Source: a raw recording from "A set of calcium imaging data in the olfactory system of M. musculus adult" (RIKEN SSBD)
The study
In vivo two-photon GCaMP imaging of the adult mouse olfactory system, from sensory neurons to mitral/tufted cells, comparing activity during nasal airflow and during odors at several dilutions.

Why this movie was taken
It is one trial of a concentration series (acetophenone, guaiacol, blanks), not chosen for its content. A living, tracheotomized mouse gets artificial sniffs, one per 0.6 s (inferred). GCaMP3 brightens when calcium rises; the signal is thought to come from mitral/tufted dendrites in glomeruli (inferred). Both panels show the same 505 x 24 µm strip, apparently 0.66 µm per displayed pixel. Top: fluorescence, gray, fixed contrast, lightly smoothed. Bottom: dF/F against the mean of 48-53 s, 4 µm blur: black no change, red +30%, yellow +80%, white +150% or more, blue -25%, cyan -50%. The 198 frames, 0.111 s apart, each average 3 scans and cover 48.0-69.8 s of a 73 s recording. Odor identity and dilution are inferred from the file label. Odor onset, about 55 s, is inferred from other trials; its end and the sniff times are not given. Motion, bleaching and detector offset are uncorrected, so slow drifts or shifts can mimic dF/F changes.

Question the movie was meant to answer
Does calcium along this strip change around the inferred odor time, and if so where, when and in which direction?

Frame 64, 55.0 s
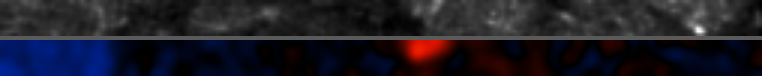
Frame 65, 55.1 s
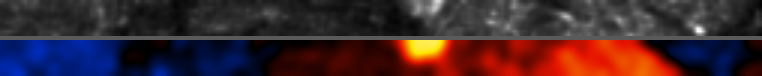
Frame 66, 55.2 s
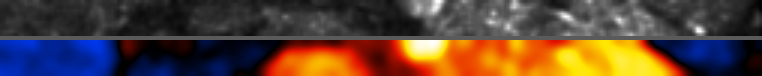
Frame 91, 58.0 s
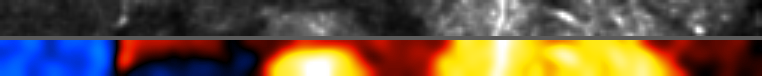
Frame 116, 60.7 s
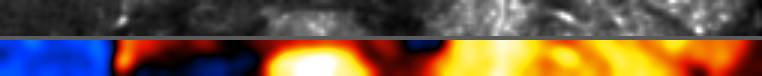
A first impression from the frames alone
One glomerular territory goes low, loses its sniff rhythm for the whole odor response, then resumes it in phase. Seen: the patch misses its rebound after 55.0 s, settles near -25% with swings of about 1% (about 8% before) while neighbours pulse strongly, and recovers within about one sniff of the collapse with its old timing. The suppression has a sharp border and hardly fades over 6 s, although several excited territories adapt. A blank trial lacks it, and acetophenone at two dilutions reproduces it (per the notes). A uniform focus shift would not spare one territory's rhythm. Known: odors can suppress mitral/tufted calcium, often together with reduced glutamate input. Inference: airflow-driven input is cut off at the receptor (inhibitory odor action) or by presynaptic or lateral inhibition. A calcium or indicator floor could also flatten the rhythm, so a flat trace does not prove that input is absent.

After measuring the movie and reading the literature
An odor quiets one glomerulus's sniff rhythm
In all three acetophenone trials from what appears to be one mouse, one small patch of the olfactory bulb dims and almost stops its breath-like pulsing, then brightens and pulses again within a few artificial sniffs.

What is missing comes first. No file measures sensory input, glutamate or a static fluorophore, so the mechanism is untested, and my attempt to predict the no-drive level from the baseline rhythm failed. There is one patch, apparently one mouse, and one trial per condition.

What is seen: before the odor the left-end patch pulses with each artificial sniff. At about 55 s, the inferred onset, it misses its next rebound and sinks to about 0.53 of baseline in the gray panel (about -25% in the dF/F panel; true zero is unknown). In 9 of 9 odor-period cycles the pulse is at most 0.061, against at least 0.249 in 21 non-odor cycles, and all 30 sub-blocks agree. The 0.6 s amplitude drops from 0.147 to 0.016 and returns to 0.146. A small residue survives. Pulsing returns in about one sniff, brightness in about three; old timing is kept to 0 ± 4 ms, as an external sniff generator would ensure.

It repeats in 2 of 2 other acetophenone trials and is absent in the one blank; guaiacol gives a weak, brief dip.

Could processing have made it? Averaging three scans applies equally to all frames and treats the pre-odor, blank and odor periods alike, so it cannot create the change. Display contrast changes the stated percentage, but not the rhythm ratio. No pixel in the patch is clipped to black. The excerpt, 48-69.8 s, contains both baseline and recovery. The dF/F baseline and blur were avoided by using the gray panel. The patch does not move sideways at 1:300, and fine and coarse texture shrink nearly alike (0.365, 0.419), unlike defocus.

Against the first reading: at 1:8100 two other territories are also suppressed, and one turns to excitation at higher concentration. Small right-end bins are suppressed even in the blank. At 1:8100 the rhythm partly regrows during odor. An indicator floor may contribute but does not alone explain the rhythm.

The best reading is odor-evoked suppression that probably removes much of the airflow-locked drive. Receptor, presynaptic, external tufted and postsynaptic causes cannot be separated; strong neighbour excitation accompanies all three suppressing trials. The nearest opened work reports odor-suppressed mitral/tufted glomeruli across dilutions (PMC11908152); dual imaging favors reduced glutamate (PMC8059884). What remains is a cycle-resolved example in one patch. The probable source, Iwata et al. 2017, was unavailable and may already plot it.

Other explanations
1. Postsynaptic or lateral inhibition. For: strong excitation in the same strip in 3 of 3 suppressing trials, so odor and neighbour excitation are confounded. Weakly against: already complete at 1:8100; guaiacol gives a small dip with weak excitation. About 0.38; untested.
2. Calcium/indicator floor as sole cause of the flat rhythm. Against: at 1:100 rhythm is 0.011 at mean 0.60, before the mean falls to 0.54; at 1:8100 it grows 0.011 to 0.039 at mean 0.51-0.55. Sole cause about 0.07; contributing about 0.4. This concerns the rhythm only and overlaps the suppression readings.
3. Detector or baseline sag. Against: texture is scaled (slope 0.39, r about 0.94), not offset; a subtraction would leave rhythm amplitude unchanged. About 0.01.
4. Focus or movement. Against: P shifts at most 0.04 px at 1:300 (0.24 px at 1:8100); fine and coarse texture shrink almost alike (0.365 and 0.419; post 1.01 and 1.04), whereas blur should remove fine texture preferentially. The slightly larger fine loss leaves a small focus contribution possible. As cause about 0.02.
5. Bleaching or saturation. Against: texture and level return; no black-clipped pixels in P; 0.03% saturated overall.
6. Processing: see full report.

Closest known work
Nearest opened: PMC11908152 (passages): mitral/tufted glomeruli suppressed by odors including acetophenone across concentrations, with decreasing and suppressed-then-excited classes near excited ones. Same: odor-suppressed glomeruli, whose suppressed-to-excited class matches this strip's right end. Differs: awake mice, GCaMP6f; the passages read do not treat loss of an imposed airflow rhythm. Left as new: only the cycle-by-cycle near-loss of the 0.6 s rhythm with preserved timing, in one patch.
PMC8059884 (passages): suppressed mitral/tufted calcium nearly always with reduced glutamate. Differs: input imaged; slow or awake breathing.
PMC6597857 (passages): inhalation-linked suppression, rarer at 0.25 Hz than in the 2 Hz work it cites (Economo 2016, not opened).
PMC7378796 and PMC13116878, passages: sniff-locked or airflow-driven basal activity; the latter notes it permits 'inhibited glomeruli'.
PMC7335155 (passages): antagonism in sensory neurons; cites Inagaki 2020 and Xu 2020, neither opened (PMC7443284 unavailable).

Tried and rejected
Pulse-train fit of the zero-drive level: too poorly constrained. First registration script failed. P+rim registration gave meaningless shifts during odor because the pattern changes; P alone was used. 'Only one territory' holds at 1:300 and 1:100 (only the 11 bins x=0-110 meet mean below 0.85 and rhythm below half) but not at 1:8100, where x=190-230 and 690-730 also qualify; small right-end bins qualify even in the blank (660, 730) and guaiacol (700, 710). Excited territories also lose rhythm, after the odor (x=450-540: 0.060 to 0.008). Residual rhythm from scattered light: at 1:300 its phase (0.099 s) differs from the most excited areas (0.002-0.071 s) but is close to the rim (0.088 s), so light from the rim is not excluded.

